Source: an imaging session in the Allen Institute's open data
# Cells at the top of layer 2 prefer fast gratings and burst after the visual cortex pauses

Layer 2/3 of the mouse's primary visual cortex is often treated as one population. In this mouse its top edge behaved differently from the rest. About a quarter of the neurons there preferred very fast gratings, which lowered the activity of the cortex below. These "fast cells" were, oddly, slow to respond. They waited about 0.3 s and became active just after a brief pause in the cells around and beneath them.

The same sequence, a general pause and then a burst of the fast cells, appeared when a slow grating vanished. It also appeared several times a minute in front of a blank screen. The evoked bursts weakened when the mouse ran. The fast cells therefore look less like simple detectors of speed than like an ensemble that the resting circuit can recruit when its ongoing activity is interrupted. That reading is a hypothesis drawn from one hour in one animal, and the evidence for and against it follows.

## The circuit and the experiment

Visual signals from the thalamus arrive mainly in layer 4 and pass up to layer 2/3. Above that lies layer 1, which has few cell bodies and carries axons from higher cortical areas and the thalamus. Other work shows that position within layer 2/3 matters. Lower pyramidal cells receive more input from layer 4, while upper ones draw a larger share from within their own layer (Weiler et al., 2022).

The mouse was a female of nearly six months. Her neurons, excitatory and inhibitory alike, expressed the calcium indicator jGCaMP8s in a form concentrated in the cell body. Eight planes, each 400 µm square and lying 45 to 323 µm deep, were imaged 10.7 times a second and yielded 1,485 cells. Here "upper" means the 434 cells at 85 and 128 µm, around the border of layers 1 and 2. "Deeper" means the 1,003 cells from 170 µm down. Activity is given as ΔF/F, the percentage change in a cell's fluorescence. A "burst" is a brief joint rise in many cells, since single spikes were not resolved.

There was no task or reward. Gratings drifted in one of eight directions for 2 s, with 1 s of grey between them. Contrast blocks varied contrast from 5 to 80% at a drift rate of 1 Hz. Speed blocks varied the rate from 1 to 15 Hz, or 25 to 375 degrees per second, at 80% contrast. The two kinds alternated over four 14-minute blocks, with six minutes of grey halfway. Stripe width was fixed, so speed and flicker rate rose together. The logged stimulus times were one second late, and all times here follow the display's own timing signals.

The mouse sat still on 87% of trials, and results refer to stillness unless stated. The standard properties were present: 59% of cells distinguished among the directions of a strong, slow grating.

## Fast cells lie along the top of layer 2

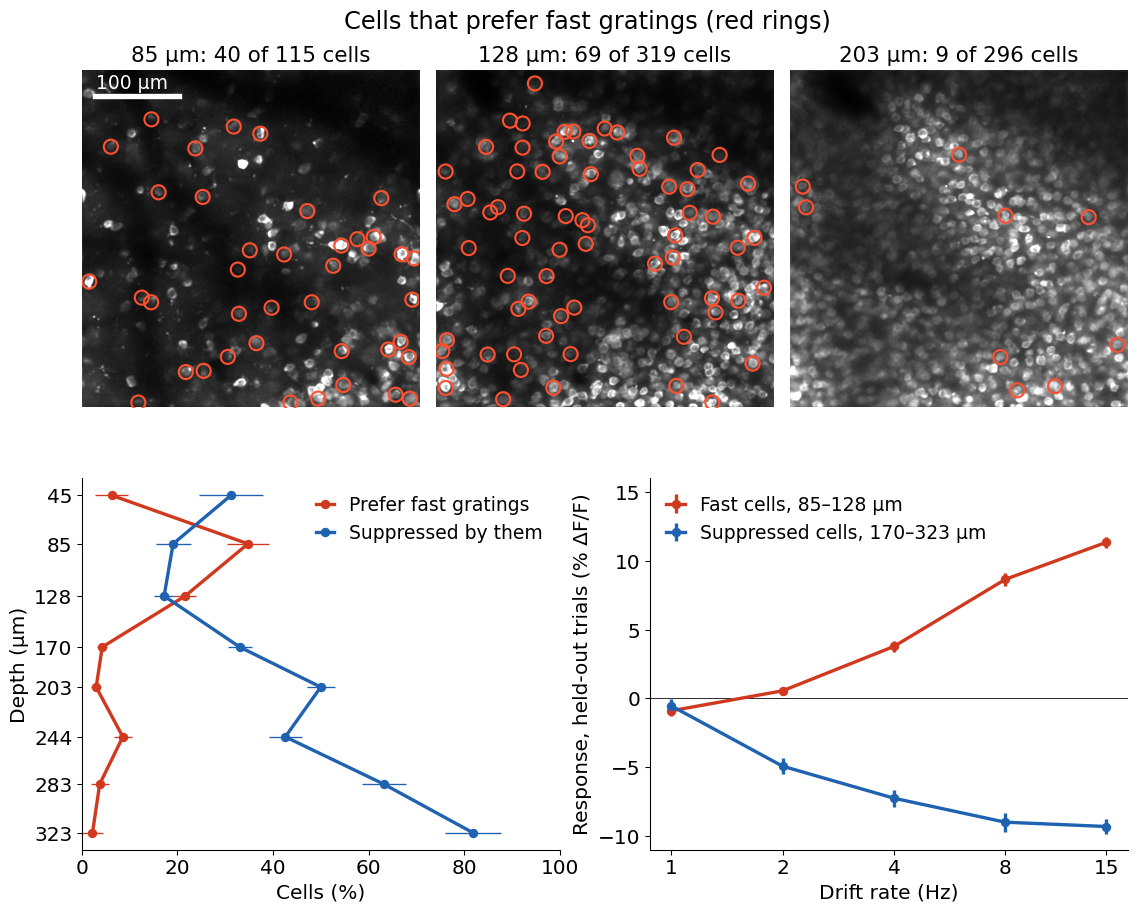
A cell counted as preferring fast gratings if 8–15 Hz drift raised its activity above both the preceding grey and its response to 1–2 Hz. Such cells made up 35% of the plane at 85 µm, much of which lay in lowermost layer 1, and 22% at 128 µm, but only 4.7% of the deeper cells. They were also rare higher in layer 1, at 3 of 48 cells. The 109 in the two upper planes are the fast cells of this account, and the other upper cells are their neighbours.

Their preference was strong and stable. Cells identified in one speed block and measured in the other responded with −0.9% at 1 Hz, 3.8% at 4 Hz and 11.3% at 15 Hz. For 71 of the 109, the best rate was the highest tested, so their true optimum may lie beyond it. As a group they responded on 98 of 99 presentations at 15 Hz. They cared relatively little about orientation. A grating at right angles to the preferred one still gave 56% of the best response, against 20% in slow-preferring neighbours.

This sheet of cells seems to follow the anatomy. The layers were slightly tilted, so that the dense cell bodies of layer 2 entered the 85 µm plane at one corner. Within the single plane at 128 µm, fast cells made up 35% of cells on the side nearest layer 1, 19% in the middle and 10% on the deepest side. This suggests a band only a few cell bodies thick, although a sideways patchiness could give the same gradient.

Stray light from surrounding tissue does not explain it, because the fast cells brightened about 14 times more than their surroundings. Nor does better image quality near the surface. Among the least noisy cells, the proportions were 36% above and 5% below.

One possible cause is their access to layer 1, where axons from the higher-order lateral posterior thalamus concentrate (Kondo et al., 2022). Another is that they are a distinct cell type. Their identity is unknown, and they could include both pyramidal cells and border interneurons.

## The cells beneath favour slow gratings, and many favour faint ones

Fast gratings pushed 45% of the deeper cells below their preceding level, compared with 18% of the upper cells. Mean deeper activity fell from 6.4% at 1 Hz to 1.9% at 15 Hz. That is lower than on the eight blank trials in the same blocks (6.5%) and lower than during the long grey period (3.4%). These "suppressed cells" thus lost ongoing activity when a fast grating appeared.

The exact fraction is less certain than the effect. It was 44% in the first speed block and 26% in the second. Subtracting all the surrounding glow lowered the overall figure to 36%, and counting only sharp calcium rises left roughly a quarter. The steep rise toward the deepest planes in the figure partly reflects blur, which mixes each cell with those around it.

The deeper cortex still saw the fast gratings. Its activity identified which of the eight directions was shown on 95% of held-out 15 Hz trials, where chance is 12.5%. Random sets of 109 deeper cells scored 62%, against 48% for the 109 fast cells, though the order reversed when activity was measured from the preceding grey.

Faint gratings were very effective. At only 5% contrast the whole population identified direction on 96% of trials. Some 191 cells responded more to 5–10% contrast than to 40–80%, while about 250 did the opposite. The low-contrast cells made up 19% of cells from 203 µm down and 6% of upper cells. About half of their mean rise also occurred on blank trials, and so reflects recovery from the previous grating. But 82% were tuned for direction at low contrast, which recovery cannot produce.

Low-contrast preference is known in layer 2/3. It has been attributed to somatostatin interneurons, which inhibit pyramidal cells at high contrast but are held back by VIP interneurons at low contrast (Millman et al., 2020). Here 59% of the low-contrast cells were also suppressed by fast gratings, against 45% of all deeper cells. A plausible account is that strong, fast stimuli recruit broad inhibition while exciting only a few deeper cells. A loss of steady thalamic drive would look the same in calcium.

## The fast cells respond late

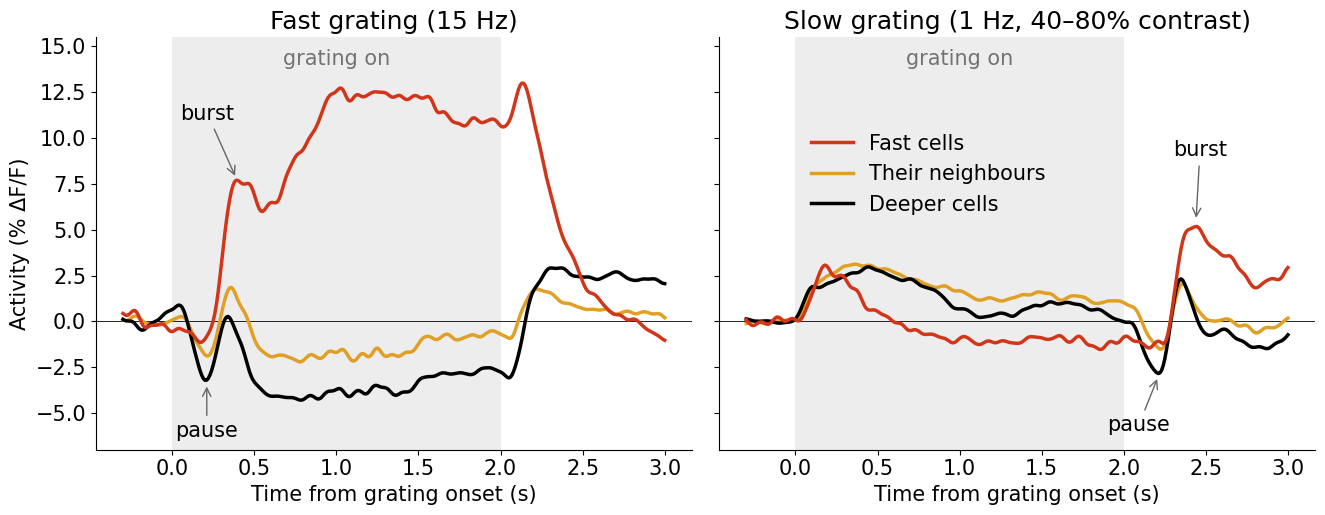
When a 15 Hz grating appeared, the first large event was a fall. Deeper activity reached a trough at 0.21 s, rebounded briefly at 0.34 s and then sank for the rest of the stimulus. The fast cells' neighbours dipped and rebounded at the same moments, so the pause was not confined to the deeper planes. The fast cells stayed quiet through the trough. They then rose abruptly with the general rebound, reaching half of their first peak at 0.31 s. Unlike the other cells they stayed active, and climbed again to a plateau at about 1 s.

Single cells showed the same delay. Among clear responders, the median fast cell took 0.44 s to reach half its maximum. The few fast-preferring cells in deeper planes took 0.27 s with the same gratings, and slow-preferring cells took 0.21 s with slow ones. The indicator is not to blame, since the fast cells themselves gave a small, prompt response to the onset of a slow grating, peaking near 0.2 s.

A cell simply relaying fast thalamic input should respond much sooner. The delay suggests that these cells are first held down and then released, or that their excitation has to build through recurrent or feedback connections.

## The end of a slow grating triggers the same sequence

The right half of the figure shows the surprise. A strong 1 Hz grating left the fast cells slightly below baseline for most of its duration. When it vanished, neighbours and deeper cells dropped to a trough 0.22 s later, and the fast cells burst, reaching half their peak at 0.32 s. Both times match those after the onset of a 15 Hz grating to about 0.01 s, although the two events on the screen could hardly differ more.

The drop occurred on 90% of trials with strong 1 Hz gratings. The other cells rebounded too, overshooting their level late in the grating by 1–2% for a moment. The fast cells' burst averaged 6.6% above that level and lasted over half a second. It was absent after 5 and 10% contrast, present from 20% upward, and followed all eight directions. A significant rise above both the grating and the grey before it occurred in 55% of fast cells, 9% of their neighbours and 4% of deeper cells. These trials came from the contrast blocks, which played no part in identifying the fast cells.

The end of a fast grating did the reverse. There was no pause, and deeper activity rose by about 4% within a quarter of a second. For this circuit, switching a fast grating on resembled switching a slow one off.

The probable common factor is a sudden loss of effective excitation, or a wave of inhibition, followed by a rebound. The trough and the rebound in deeper cells were 0.13 s apart, about half a cycle at 4 Hz. Mouse visual cortex is known to produce bouts of oscillation near 5 Hz, both spontaneously and after stimuli (White et al., 2026). The pause and burst may be one cycle of such a rhythm.

One result argues against a simple rebound. From trial to trial, a deeper pause did not bring a larger burst (rank correlation 0.06). The two may be parallel effects of one trigger, with neither causing the other.

## The ensemble also bursts with nothing on the screen

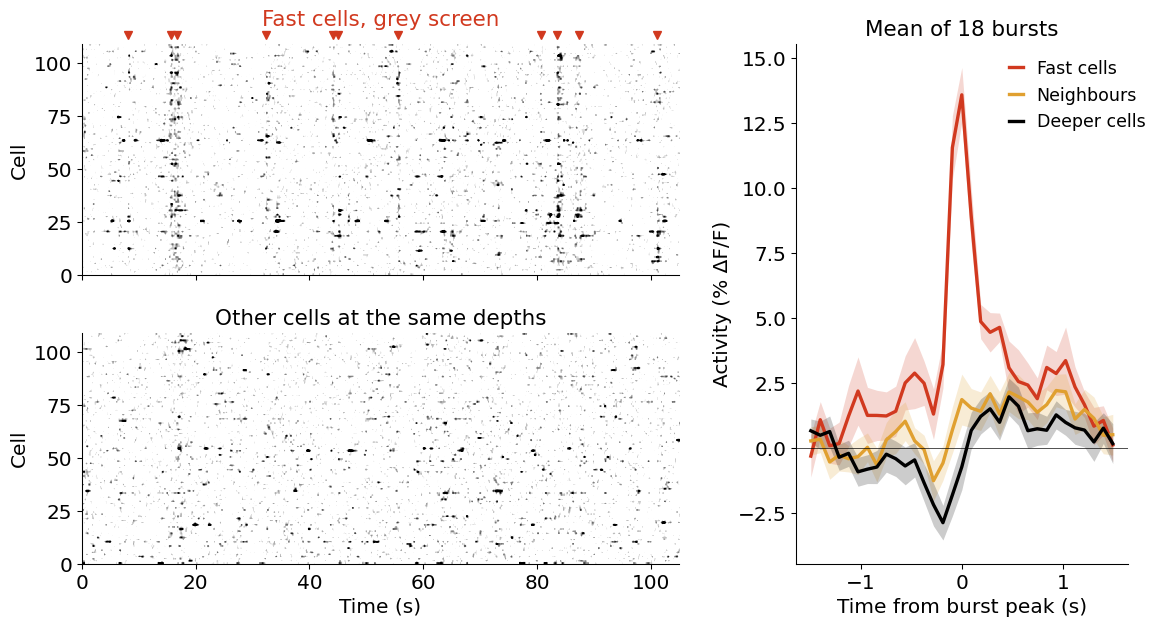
During 271 s of stillness in front of the grey screen, the fast cells burst together 18 times, or about four times a minute. The figure shows a busy stretch. Each burst lasted a few tenths of a second and clearly involved about a fifth of the group. Shifting the cells' traces in time relative to one another never produced more than three such events. Equally large groups of other upper cells typically produced two.

The bursts were selective and large. When half of the fast cells were used to mark the events, the other half rose by 11.5%, as much as for a 15 Hz grating. Intermingled neighbours rose by 1.2%. Across upper cells, the pattern of a spontaneous burst resembled the response to fast gratings (correlation 0.70) and to the end of slow ones (0.63). It bore no resemblance to the response during slow gratings (−0.02).

The order of events recurred too. Deeper activity dipped by about 3% some 0.2 s before the burst peaked, and it was below its usual level before 14 of the 18 bursts. But most dips passed without a burst. Of 68 that reached 3% or more, only 13 were followed by one, the deepest most often.

This close match between evoked and spontaneous activity was special to the ensemble. Across all pairs of cells, similar tuning barely predicted shared spontaneous activity (correlation 0.07). The fast cells probably share an input or excite one another, so that different triggers call up the same group. The triggers on the grey screen need not be internal, however. Eight of the 18 bursts came 1–3 s after a small movement of the wheel, where chance predicts three. Eye recordings were not available, and a blink or eye movement could interrupt visual input much as a vanishing grating does.

## Running blunts the preference for speed and recruits the cells below

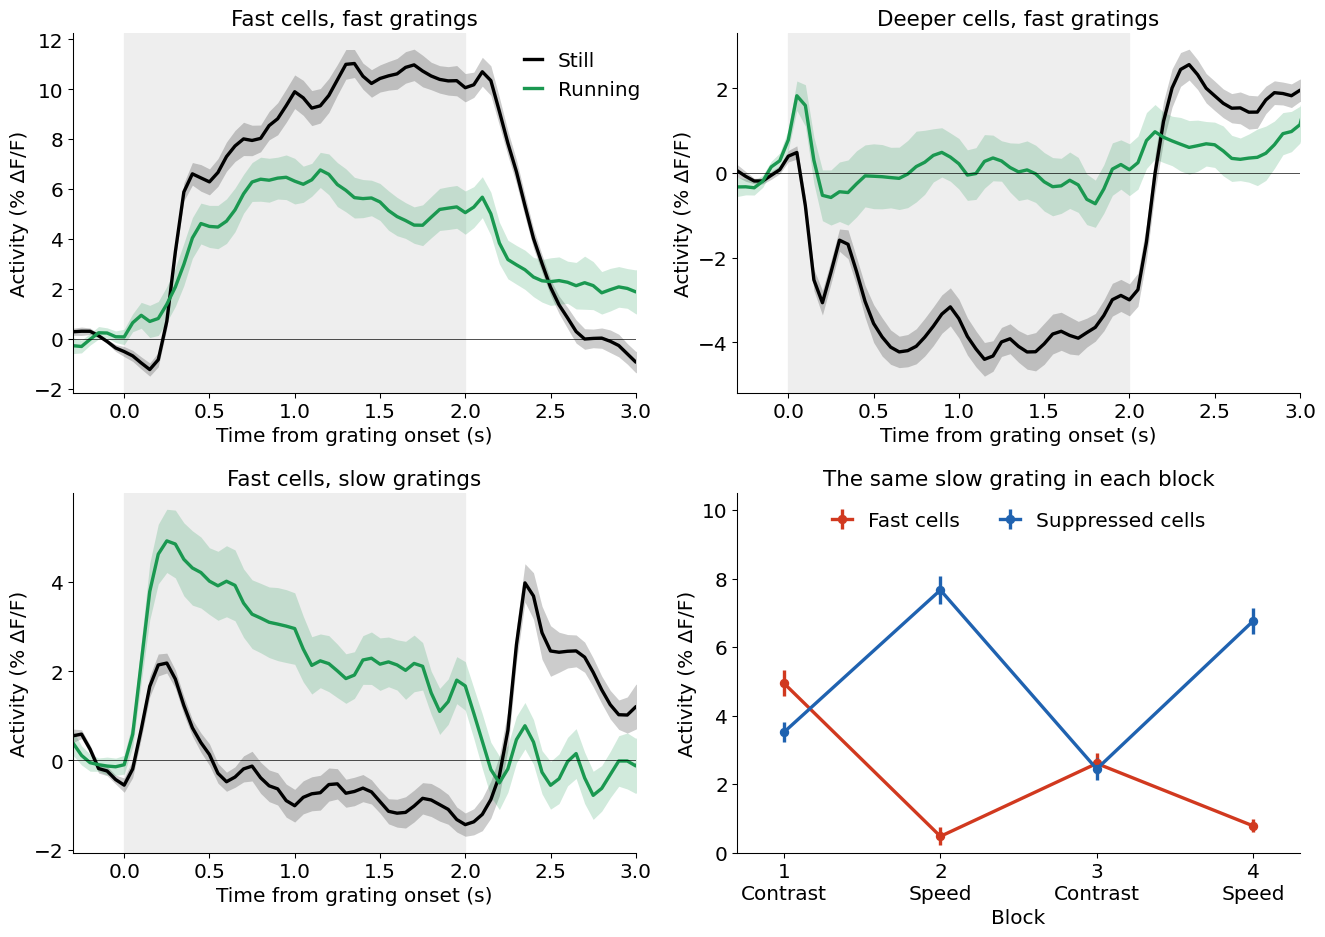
Running usually strengthens visual responses in this area, and it did so in the deeper cells. It had the opposite effect on the fast cells' preferred response. Fast gratings raised their activity by 5.3% during running, against 9.1% on nearby still trials. The sample is small, at 23 trials, but the response fell in all ten running bouts. Within 15 s of the mouse stopping it was back to full size, at 9.9%. Slow gratings, by contrast, excited these cells during running, by 2.7% against −0.7% at rest, so most of their preference was lost.

Meanwhile the net suppression of deeper cells disappeared, going from −3.6% to zero. The suppressed cells remained mostly suppressed, but other deeper cells began to respond. With equal numbers of trials, fast gratings excited 12% of upper and 2% of deeper cells at rest, and 13% and 10% during running. The sharp division by depth therefore seems largely a property of the resting cortex. Running is known to boost thalamic responses to high drift rates (Aydın et al., 2018), which could supply the excitation that deeper cells otherwise lack.

The burst after slow gratings nearly vanished. Measured from the grey before the grating, it averaged 2.6% at rest and −0.1% during running, and was smaller in 15 of 16 bouts. This sets it apart from the responses to suddenly halted motion described by Muzzu and Saleem (2021), which grow with running. Deeper activity still dropped when the grating ended, and by more than at rest, but it started higher and bottomed out near 4% instead of 1%. A reasonable guess is that running keeps cells too depolarised to rebound.

## A block of fast gratings shifts the balance

One stimulus, the 1 Hz grating at 80% contrast, appeared in all four blocks, and the last panel above shows how the circuit's activity during it changed. Across the contrast, speed, contrast and speed blocks, the fast cells averaged 4.9, 0.5, 2.6 and 0.8%. The suppressed cells moved the opposite way, at 3.5, 7.7, 2.4 and 6.8%. Overall brightness drifted during the hour, making the exact levels uncertain, but each group also alternated by 2–3% in raw brightness relative to the cells around it.

The rule held across the population. The more fast gratings excited a cell, the lower its activity sat during speed blocks (correlations of −0.50 and −0.56 in the two halves of the session). Most of the shift was also present in the grey gaps, so it was mainly a change in standing activity. It persisted when the preceding grating was the same in both kinds of block. It developed within about a minute of each switch, although running near both switches blurs that estimate.

When the first speed block gave way to the long grey screen, the suppressed cells stayed at about twice their later level for some 35 s. This happened only once, involved other cells too and could be a change in arousal.

Slow adaptation is the likely mechanism. Cells that are repeatedly driven become less active, and cells that are repeatedly held down become more so, perhaps because the inhibition onto them weakens. The speed blocks also had higher average contrast, so speed may not be the only cause.

## What this adds up to

This session shows a group of cells at the top of layer 2 that acts as a unit in three settings: during fast motion, after slow motion ends, and on a blank screen. In each, it becomes active just after the surrounding cortex dips, although most spontaneous dips bring no burst. A tuning curve alone would label these cells as tuned to high speed and miss much of that behaviour.

Whether they signal an interruption of visual input to other areas, or merely reveal a rhythm of the resting cortex, remains open. If they are rebounding, briefly silencing the thalamus in a still mouse should make these same cells burst about 0.3 s later, and should fail to do so while she runs.

